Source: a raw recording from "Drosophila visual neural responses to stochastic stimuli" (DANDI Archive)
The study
The authors image neurons of the motion-detection circuit in the optic lobe of living fruit flies during visual stimulation. They alter ion channel expression in single cell types to ask how the timing of inputs to the direction-selective T4 and T5 cells relates to speed tuning. Tm3 is one of the excitatory inputs to T4 (light edges).

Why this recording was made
It is one of many, in control and manipulated flies, and was not chosen for what it shows. This female fly carries RNAi against the calcium channel cacophony in Tm3. Tm3 axons express GCaMP6f (brighter when calcium rises), imaged by two-photon at 930 nm. One grayscale panel, enlarged 2x; scale and orientation not recorded. The excerpt covers raw frames 4345-5124 of 11577, 4 averaged per frame: 195 frames, about 0.31 s apart, 0 to 59.69 s, assuming 13 Hz (the series header says 3 Hz, taken to be an error). Averaging blurs fast changes. Frames appear already motion-corrected, with 1 px smoothing and fixed contrast; bleaching is uncorrected. What was shown to the fly during the clip is not stored; horizontal stripes or uniform flicker are probably stray stimulus light.

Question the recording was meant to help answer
How does calcium in Tm3 axons behave over time during visual stimulation when cacophony is targeted?

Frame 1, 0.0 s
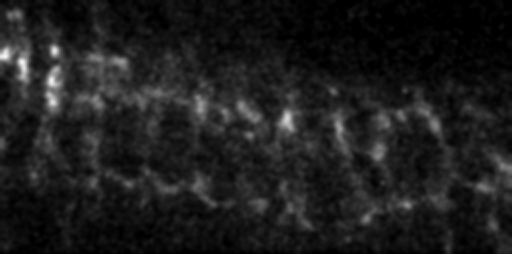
The film shows Tm3 neurons in the fly's medulla. Tm3 cells repeat across the columns that map visual space, with each axon running through the layers. From other work, the lamina neuron L1 releases glutamate, which inhibits Tm3 through chloride channels. Light reduces that release, so Tm3 depolarizes to brightening and its cholinergic terminals in deep medulla excite T4 dendrites. Depolarization opens voltage-gated calcium channels, and the calcium drives transmitter release, while pumps and buffers clear it. Cacophony is the pore-forming subunit of the fly's main presynaptic channel, so its knockdown could make the calcium signal smaller or change its timing. This clip alone has no control to judge that against.

At this moment the axons are mostly dim but unevenly so. GCaMP6f outlines two arbor-rich bands joined by thin, roughly parallel processes, probably neighbouring columns' axons crossing between layers, although the orientation is unrecorded. The compact bright swellings in one band are probably synaptic varicosities; the other band is fainter, and a cluster of swellings at one end of the row is brightest. One frame cannot tell whether those swellings hold more calcium or simply more indicator, or lie better in focus. Changes over time will separate activity from fixed structure.

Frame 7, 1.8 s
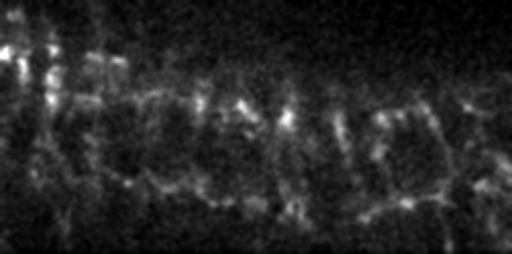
Tm3 axons across several columns start a modest, shared calcium rise late in this interval. For about the first 1.2 s the GCaMP6f signal stays low and flat. By 1.5 s, and more clearly by 1.8 s, varicosities in the middle of the row brighten together, and so do arbors in the other band, especially the stretch beneath the loop of processes. If this is calcium, the cells were probably depolarized together by brightening in the scene, as relief from L1's glutamatergic inhibition would do, with calcium entering through residual cacophony or other channels.

The brightest end cluster joins the rise too, but its gain is a smaller fraction of what it already shows, so those swellings probably hold more indicator or more resting calcium, and parts of them reach the display ceiling. Several thin processes also look sharper at 1.8 s, so a small focus shift could contribute. A sustained rise followed by decay in place would favour calcium.

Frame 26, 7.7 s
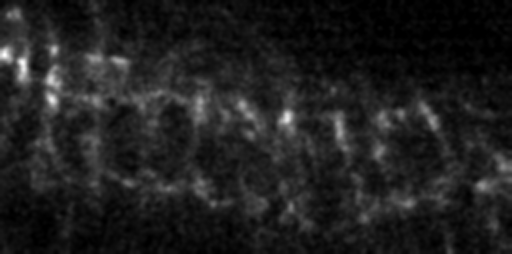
Tm3 axons hold their shared calcium rise for about 5 s, then lose most of it. From 1.8 to about 6.2 s the mid-row varicosities and the opposite band stay bright with only small fluctuations. GCaMP6f normally decays within about a second, so this plateau probably needs continued or repeated calcium entry, meaning influx persists despite the knockdown.

The signal then falls in every part of the arbor, passing its half-way level near 7.0 s in both bands with no resolvable order, and less than a quarter remains at 7.7 s. Pumps are probably clearing calcium as the drive on the cells stops. The end cluster rises and falls with the rest, by a smaller fraction.

The cell-free background is brighter and flickers while the axons are raised, and it darkens and steadies as they fall, hinting that the stimulus was flickering or moving during the raised state. Its change is only a few percent to about a tenth of the gain at the varicosities, so stray light cannot make the rise. Thin processes near the end cluster stay sharp, which also argues against a focus shift as its main cause.

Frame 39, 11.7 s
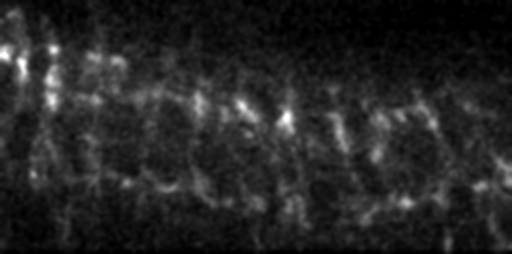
Tm3 axons stay in a low-calcium state for about 3 to 4 s, then several columns brighten together again. From about 8.3 to 11.1 s the mid-row varicosities remain dim, with only frame-to-frame flicker, and no axon shows a clear independent transient. The cells were therefore probably held near rest by tonic glutamate from L1, with calcium extrusion balancing a small leak.

Between 11.4 and 11.7 s the mid-row swellings brighten in place, as do stretches of the opposite band, including the arbors beneath the loop, and the end cluster. This second rise hits the same sites about 10 s after the first. A stimulus that alternates roughly every 5 s between a changing pattern and a steadier screen could produce it, though two onsets are not enough to establish a period. It strengthens the calcium reading: depolarized terminals can still admit calcium repeatedly, through channels that escaped knockdown or through other types. The background also lifts slightly, but far less than the varicosities.

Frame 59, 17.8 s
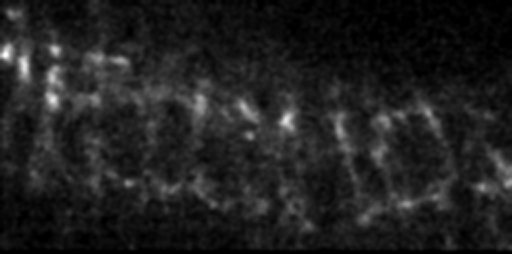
Tm3 axons hold the second calcium rise for about 5 s, then lose most of it together. From 11.7 to 15.7 s the mid-row varicosities and the opposite band fluctuate without a clear trend; they weaken by 16.9 s, pass the half-way level near 17.3 s, and keep only about a fifth of the rise at 17.8 s. The plateau shows no strong early peak, so calcium entry and extrusion were probably near balance during sustained or repeated depolarization. The drop would then follow as the drive ends and entry falls below clearance. The end cluster and the fine arbors below it fall at the same time, so those terminals share the cycle.

This fall comes roughly 10 s after the first, matching the spacing of the two rises. The stray light points to its cause: while the axons are raised, the cell-free background jumps up and down between frames, sometimes below its level in the low state, and it steadies once they fall. The cells were therefore probably driven by a flickering or moving pattern, whose bright moments repeatedly lift L1's inhibition, and rested under a steadier screen, rather than seeing simple light and dark.

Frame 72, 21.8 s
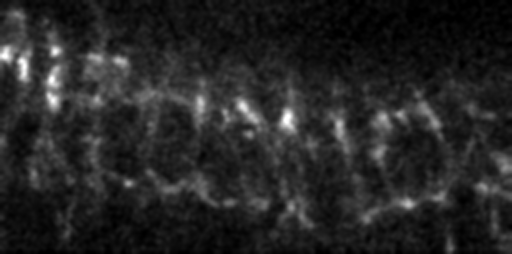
Tm3 axons finish the second fall by about 18.5 s, stay in the low-calcium state for about 3 s, then show a third shared rise. The mid-row varicosities change little until 21.2 s, pass half-way at 21.5 s and are clearly bright at 21.8 s, along with the end cluster and the opposite band, including the arbors beneath the loop.

Three onsets now fall about 10 s apart, so a repeating stimulus is better supported than chance co-activation. As the axons rise, the stray-light background starts to jump between frames again, consistent with a changing pattern returning after a steadier screen. Each bout of brightening probably lifts L1's inhibition and reopens calcium entry. The response does not visibly fade over three cycles, suggesting that the remaining channels are not lastingly inactivated and that extrusion resets the terminals between rises.

The straight process beside the loop gains signal in its lower part along with the swellings, though less than they do, so it probably shares the calcium rise.

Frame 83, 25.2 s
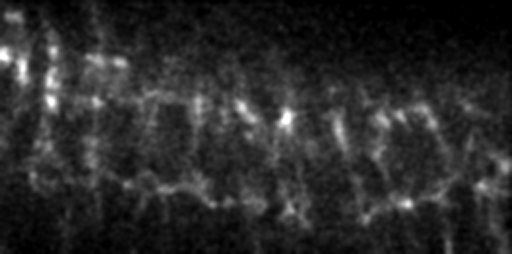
Tm3 axons hold their third shared calcium rise through this interval, about 3.4 s after it became clear. The mid-row varicosities and the opposite band, including the arbors beneath the loop, mainly flicker from frame to frame, with perhaps a slight upward creep and no convincing fall by 25.2 s. As in the first two cycles, the terminals probably stay depolarized, or are depolarized again and again, while residual calcium entry roughly balances extrusion. Any fast peak at onset would be blurred by the averaging, so a flat plateau does not show that the knockdown removed one.

The straight process beside the loop becomes easier to trace in its lower part, most clearly at 24.6 and 24.9 s, while the swellings stay bright. Small, irregular tissue movement through the focal plane probably accounts for some of the changes in fine processes.

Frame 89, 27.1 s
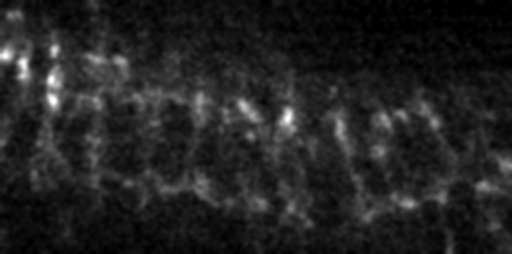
Tm3 axons are leaving their third shared calcium rise, about 5.5 s after it began. Until 26.5 s the varicosities and the opposite band only flicker. By 26.8 s the upper loop, the arbors beneath it and the elongated mid-row swelling look weaker, and by 27.1 s most sites have lost about half of their gain in place. The brightest mid-row varicosity looks strong for one frame longer and then falls with the rest.

This is the third fall at a spacing near 10 s, so it fits an expected pause in the stimulus: calcium entry drops while pumps continue to clear what is already inside. The fall is still partial, probably because clearance and GCaMP6f unbinding take time. The brightest varicosity partly fills the display range, so its short lag may be clipping rather than slower clearance. No layer clearly leads another within the 0.31 s resolution.

The background darkens and steadies as well, as it did in the earlier falls.

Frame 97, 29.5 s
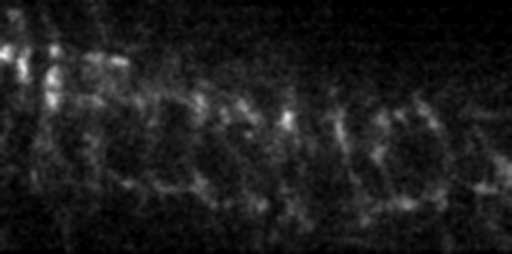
Tm3 axons complete the third fall and settle into the low-calcium state. From about half of the raised gain at 27.1 s, the mid-row varicosities and the opposite band drop to roughly a quarter or less by 28.0 s and then decline unevenly to the low level by 29.5 s, staying in place. Averaged over the falls so far, the loss is gradual, with a time constant of about a second, as expected if calcium entry drops and pumps, buffers and GCaMP6f unbinding set the pace. The low level is no lower than in the first two cycles, so bleaching does not explain the tail.

The end cluster loses signal too, most visibly in its lowest swelling, which stays high to 27.4 s and is low by 28.0 s. Those terminals therefore share the cycle, with high indicator content or resting calcium keeping them brighter than the others.

No axon shows a convincing separate transient. The straight process beside the loop is sharp at 29.2 s and fades again at 29.5 s while calcium stays low, which points to irregular tissue movement.

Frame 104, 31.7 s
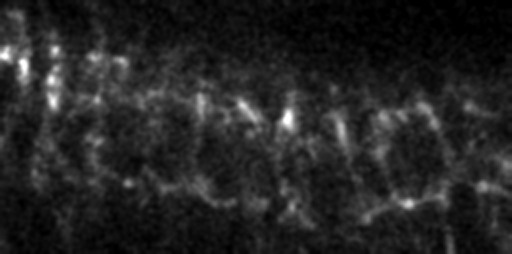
Tm3 axons stay in the low-calcium state until 31.4 s, then begin a fourth shared rise. Through that wait the varicosities only flicker and no axon shows a convincing separate transient. By 31.7 s the mid-row varicosities, the upper swellings of the loop and the arbors beneath it have all brightened in place, and so has the end cluster.

Four onsets now fall close to 10 s apart, so the rhythm is very probably imposed by the stimulus. Most of the step takes about one averaged frame, so calcium entry through the remaining channels probably starts promptly once brightening lifts L1's inhibition, though a delay of tens of milliseconds would be hidden.

The gain is uneven at this moment: the swelling on the loop's inner flank has hardly brightened, and the opposite band away from the loop is only about half-way up. The arbors beneath the loop already looked slightly stronger at 31.4 s, before the main rise, so tissue movement or noise may add to the local differences. Background also lifts slightly, as in earlier rises.

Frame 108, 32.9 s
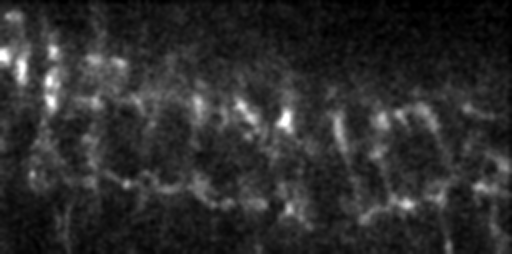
Tm3 axons complete and hold their fourth shared calcium rise over this 1.2 s. Most of the gain was there by 31.7 s, but the mid-row varicosities, the end cluster and the opposite band keep brightening, with flicker, to 32.6 to 32.9 s. Residual calcium entry and extrusion therefore probably need about a second to come into balance, which fits indicator kinetics and a drive that continues after onset. The arbors beneath the loop dip at 32.3 to 32.6 s and recover by 32.9 s, which is within the frame-to-frame variation.

Some of the change at 32.9 s is probably movement and stray light. Thin processes sharpen and the opposite band's arbors link into a more continuous strand. The swelling on the loop's inner flank, which had barely joined the rise at 31.7 s, jumps well up at 32.0 s and then fluctuates, so it shares the rise, and its weak start probably reflected focus or noise rather than a distinct calcium response.

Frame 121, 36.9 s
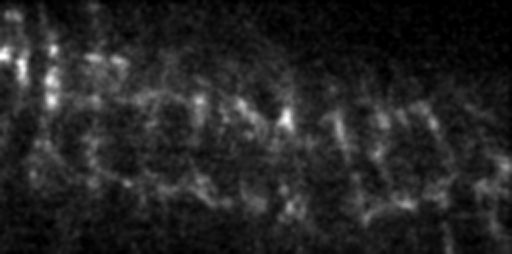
Tm3 axons hold their fourth shared calcium rise for about 5 s, then start to lose it. The varicosities and the opposite band mostly flicker until 36.6 s, when only slight weakening shows. By 36.9 s the loop's upper swellings, the swelling beneath the loop and the elongated mid-row swelling are clearly dimmer in place. This fourth fall keeps the spacing near 10 s, so the drive that lifts L1's inhibition has probably paused, letting pumps outpace the remaining calcium entry.

The brightest mid-row varicosity keeps slightly more of its gain at 36.9 s, but so do the opposite-band swellings below it, so the difference does not separate one layer from the other. Local clearance, clipping at the brightest site or noise could all explain such small differences within a frame. The loop's inner-flank swelling loses part of its gain as well, irregularly. The background darkens and steadies, as in earlier falls.

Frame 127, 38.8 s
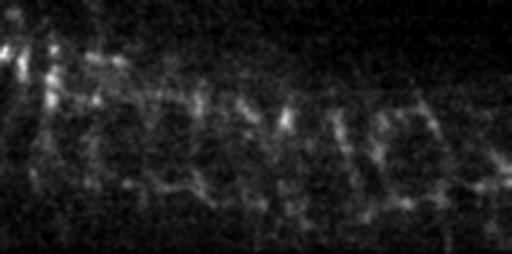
Tm3 axons finish the fourth fall and settle into the low-calcium state by a gradual decline shared by both bands. About half of the gain remains at 37.2 s and roughly a quarter at 37.8 s, in the opposite band's swellings and in the elongated mid-row swelling alike, and almost none at 38.8 s. With the drive probably paused and L1's inhibition back to a steady level, calcium entry stays low while pumps remove what buffers and GCaMP6f release.

The two bands fade together, so nothing here calls for slower clearance in one layer. Out-of-plane movement still affects fine structure: a curved process near the end cluster appears sharply only at 37.2 s, and the far end of the opposite band becomes a thin strand at 38.8 s. No axon shows a convincing separate transient, and the end cluster remains brightest although it loses its gain too, consistent with high indicator content or resting calcium.

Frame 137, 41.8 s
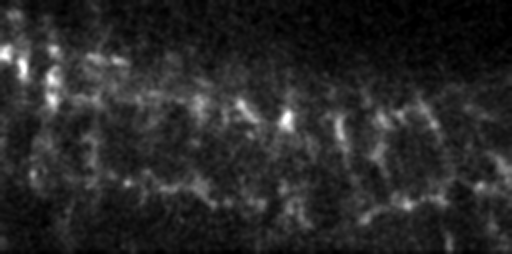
Tm3 axons stay in the low-calcium state for about 2.4 s more, then start a fifth shared rise. The arbors beneath the loop and the mid-row varicosities are at their weakest around 40.9 to 41.2 s, a small further decline consistent with slow calcium clearance. The rise begins at 41.5 s, and by 41.8 s the brightest varicosity, its elongated neighbour, the mid-row swelling nearest the end cluster, the upper loop, the end cluster and both stretches of the opposite band have brightened in place. This onset again comes about 10 s after the last, so the remaining calcium entry still restarts on each presumed release from L1's inhibition, with no obvious fatigue.

Both bands rise within the same 0.6 s step, as they have fallen together before, so neighbouring columns and layers are probably driven by one visual event.

Background lifts and begins to flicker again, so stray light adds a little to the rise.

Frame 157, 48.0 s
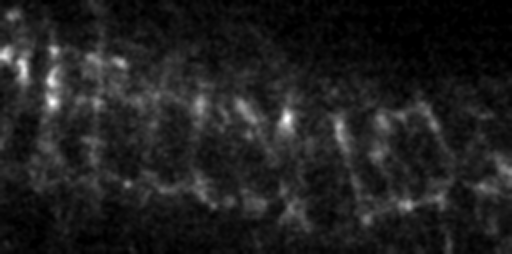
Tm3 axons hold their fifth shared calcium rise to about 46.8 s, then lose most of it by 48.0 s. They pass the half-way level near 47.6 s, about 10.5 s after the fourth fall, so this raised state lasts nearly 6 s, slightly longer than the one before. The drive probably paused a little later this time, letting extrusion outpace the remaining calcium entry. During the plateau, the varicosities mostly flicker. The swelling beneath the loop grows stronger from 44.0 to 46.8 s, but its strand also becomes more continuous, so focus may explain the gain.

At 47.1 s the upper loop and the elongated mid-row swelling have begun to dim in place, while the swelling beneath the loop is still near its raised level. Here the band beneath the loop is the last to fall, so a fixed order of clearance between the layers is not supported.

The end cluster's lowest swelling fluctuates through the fall, more like movement or noise than calcium. Its fine arbors fade by 48.0 s as the background darkens.

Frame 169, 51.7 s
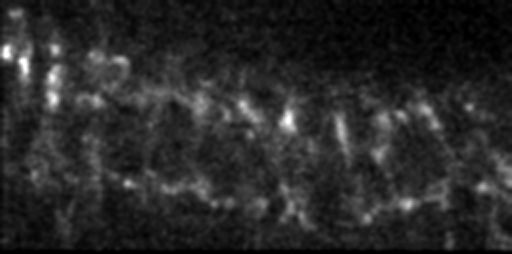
Tm3 axons remain in the low-calcium state for about 3 s more, then begin a sixth shared rise. The brightest mid-row varicosity and the swelling beneath the loop weaken gradually and unevenly until 51.1 s, consistent with slow calcium clearance after entry has dropped. By 51.7 s both have brightened in place, along with the elongated mid-row swelling, the upper loop and other stretches of the opposite band.

Six onsets are now spaced close to 10 s, and no obvious fatigue appears. The remaining calcium entry is therefore probably re-engaged each time L1's inhibition lifts, with the low phase long enough to reset the terminals. Without a control, this does not show how much entry the knockdown removed.

A hooked process near the end cluster sharpens at 51.7 s, joined to one of the swellings beside it. It is not the curved process seen at 37.2 s, which reached toward the opposite band. This change probably reflects tissue movement, and the lifted background may add a little stray light to the rise.

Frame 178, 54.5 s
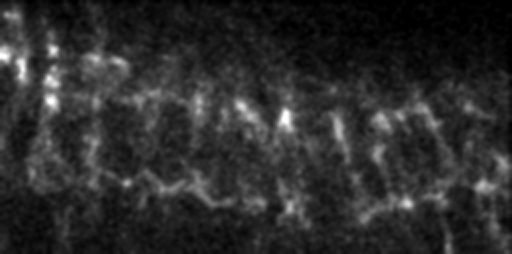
Tm3 axons hold their sixth shared calcium rise through this interval, about 3 s after it began. It reaches its plateau by 52.3 s, and after that the brightest mid-row varicosity, its elongated neighbour and the swelling beneath the loop stay bright and mainly flicker. As in earlier cycles, the terminals probably remain depolarized, or are repeatedly depolarized, while L1's inhibition is relieved, with the remaining calcium entry roughly matched by extrusion. A similar plateau this late argues against strong cumulative inactivation of the entry pathway, but cannot show which channels carry it.

The clearest changes in fine structure do not look like calcium. Beside the end cluster, the hooked process loses its sharp outline by 52.3 s, leaving two patches at its top, while the arbors below the cluster become more distinct by 54.5 s. The opposite band also links into a continuous strand at 52.9 and 54.5 s, but less so between. Such mixed, reversible gains and losses among neighbours fit slight tissue movement through the focal plane better than separate activity in single axons.

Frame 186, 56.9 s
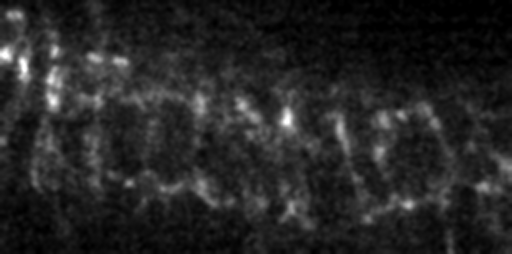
Tm3 axons hold their sixth shared calcium rise until about 56.3 s, then begin to lose it. By 56.6 s the loop's upper swellings and the swelling beneath it look weaker, and by 56.9 s both are clearly dimmer in place, along with the elongated mid-row swelling. The brightest mid-row varicosity has lost less, and the stretches of the opposite band away from the loop are still near their raised level. This sixth fall keeps the spacing near 10 s, so the drive has probably paused again, letting extrusion outpace residual calcium entry.

The sites that fall early lie in both bands around the loop, and the sites that hold on also lie in both bands. That argues against slower clearance in one layer and favours small local differences, or noise within a frame.

The loop's inner-flank swelling stays compact, and the straight process beside the loop becomes traceable to the opposite band, as it did in earlier frames with calcium both high and falling. Slight movement probably contributes. The background darkens and faint stripes return as stray light settles.

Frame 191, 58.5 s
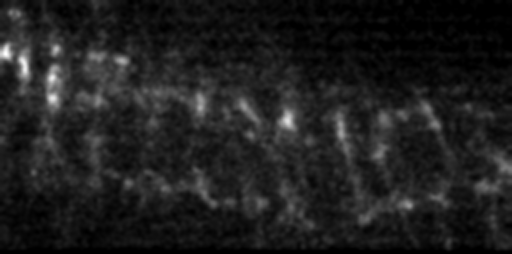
Tm3 axons complete the sixth fall and settle toward the low-calcium state. The opposite band's swellings below the brightest mid-row varicosity, and the elongated mid-row swelling, lose most of their gain by 57.2 to 57.5 s and then fade further with flicker. The brightest varicosity weakens a little more gradually and is clearly dimmer by 58.5 s. This fits calcium entry dropping as the drive pauses, with clearance and GCaMP6f unbinding taking about a second. High indicator content could also make that varicosity appear to lag.

The loop's inner-flank swelling also loses its compact signal after 56.9 s, irregularly. Across the six cycles it has risen and fallen with the rest, but by only about a fifth of its low level. Arbors below the end cluster fade too, as the background darkens slightly.

No axon shows a convincing separate transient. The knockdown axons thus still cycle together late in the clip, but without a control their residual calcium entry cannot be compared with normal.

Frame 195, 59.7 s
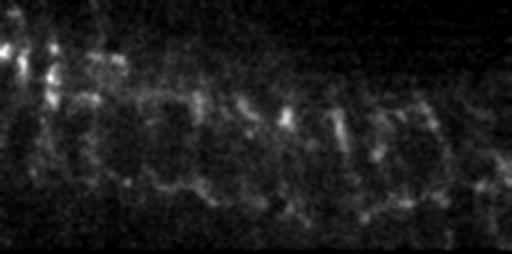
Tm3 axons stay in the low-calcium state to the end of the clip, with the mid-row varicosities and the opposite band only flickering. No seventh rise appears. At the established spacing it would begin near 61.5 s, so this quiet is expected if the drive is paused and L1's inhibition still holds the cells near rest.

The clearest change is structural. From 59.1 s a thin process beside the end cluster's lowest swelling sharpens, and that swelling separates more distinctly from its neighbour, so slight movement through the focal plane is more likely than a local calcium event. The loop's inner-flank swelling brightens at 58.8 s and is low again at 59.1 s. That single-frame flicker says little about its calcium.

Overall, these Tm3 axons show six shared rises 10 s apart, each lasting about 5.4 to 5.9 s between half-levels, without obvious fatigue. Calcium entry therefore probably persists despite the knockdown, but its reduction or altered timing cannot be judged without controls and the stimulus record.

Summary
Tm3 axons carry brightening signals through the medulla to T4. From other work, light reduces glutamate release from L1, Tm3 depolarizes (with GABA receptors also shaping the response, PMC6845231), voltage-gated channels admit calcium, and pumps clear it. Here the GCaMP6f signal in varicosities of several columns rises together six times, passing half-way at 1.6, 11.5, 21.5, 31.6, 41.6 and 51.6 s, a period of 10.0 s. The brightest parts of the arbor gain 33 to 42% over the low state. Most of each rise comes within one or two frames, and it is complete after one to two seconds. The raised state lasts 5.4 to 5.9 s, then falls through half-way at 7.0, 17.3, 27.1, 37.1, 47.6 and 57.1 s with a time constant of about 1.1 s. Both bands and the bright end cluster take part, with no consistent order between bands. The axons are low again at 59.7 s, before a seventh rise would be due.

The shared rhythm probably comes from a stimulus repeating every 10 s, though none is recorded. Stray light jumps between frames while the axons are raised, sometimes below its low-state level, and is steadier while they are low. A flickering or moving pattern alternating with a steadier screen therefore fits better than simple light and dark. Stray light adds only a few percent to about a tenth of the gain at the main varicosities. Slight tissue movement explains many changes in fine processes.

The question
The movie answers this partly. With cacophony targeted, Tm3 axon calcium probably still alternates between low and raised states about every 5 s, without obvious fatigue. The low frames at 0.0, 20.3 and 59.7 s contrast with the raised frames at 22.2 and 32.9 s, most clearly in the mid-row varicosities and the arbors beneath the loop. Two other flies with the same knockdown show a similar 10 s cycle. Calcium entry therefore probably persists, through cacophony that escaped knockdown or other channels. Whether the knockdown made responses smaller or slower is not answered. The two control clips examined show irregular transients instead of this cycle, so they may come from other stimulus segments and cannot be matched, and knockdown was not measured. Averaging to 0.31 s hides fast kinetics, and all times rest on the assumed 13 Hz.

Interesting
1. The raised state is sustained, although Tm3 responses to 5 s light flashes were described as transient in other work (PMC6845231). Lost cacophony might remove a fast component, but the flickering stray light suggests the stimulus drives the cells repeatedly. Confidence: high for the plateau, low for its cause. Test: unaveraged imaging with logged steps and flicker in control and knockdown flies, subtracting cell-free background.

2. Sites differ in fractional gain: about 20 to 30% in the end cluster, 40% in the brightest mid-row varicosity and 60 to 70% in the swelling beneath the loop and the opposite band. High indicator content or resting calcium, overlap of quiet processes and clipping at the brightest sites could explain this without different channels. Confidence: moderate for the difference, low for its cause. Test: a co-expressed red reference to correct for indicator amount and movement.

3. The swelling on the loop's inner flank follows the cycle, but gains only about 19% and fluctuates more. It could have few calcium channels, a different visual input or simply unstable focus. Confidence: low. Test: volumetric imaging, receptive-field mapping and labelling of tagged endogenous cacophony.

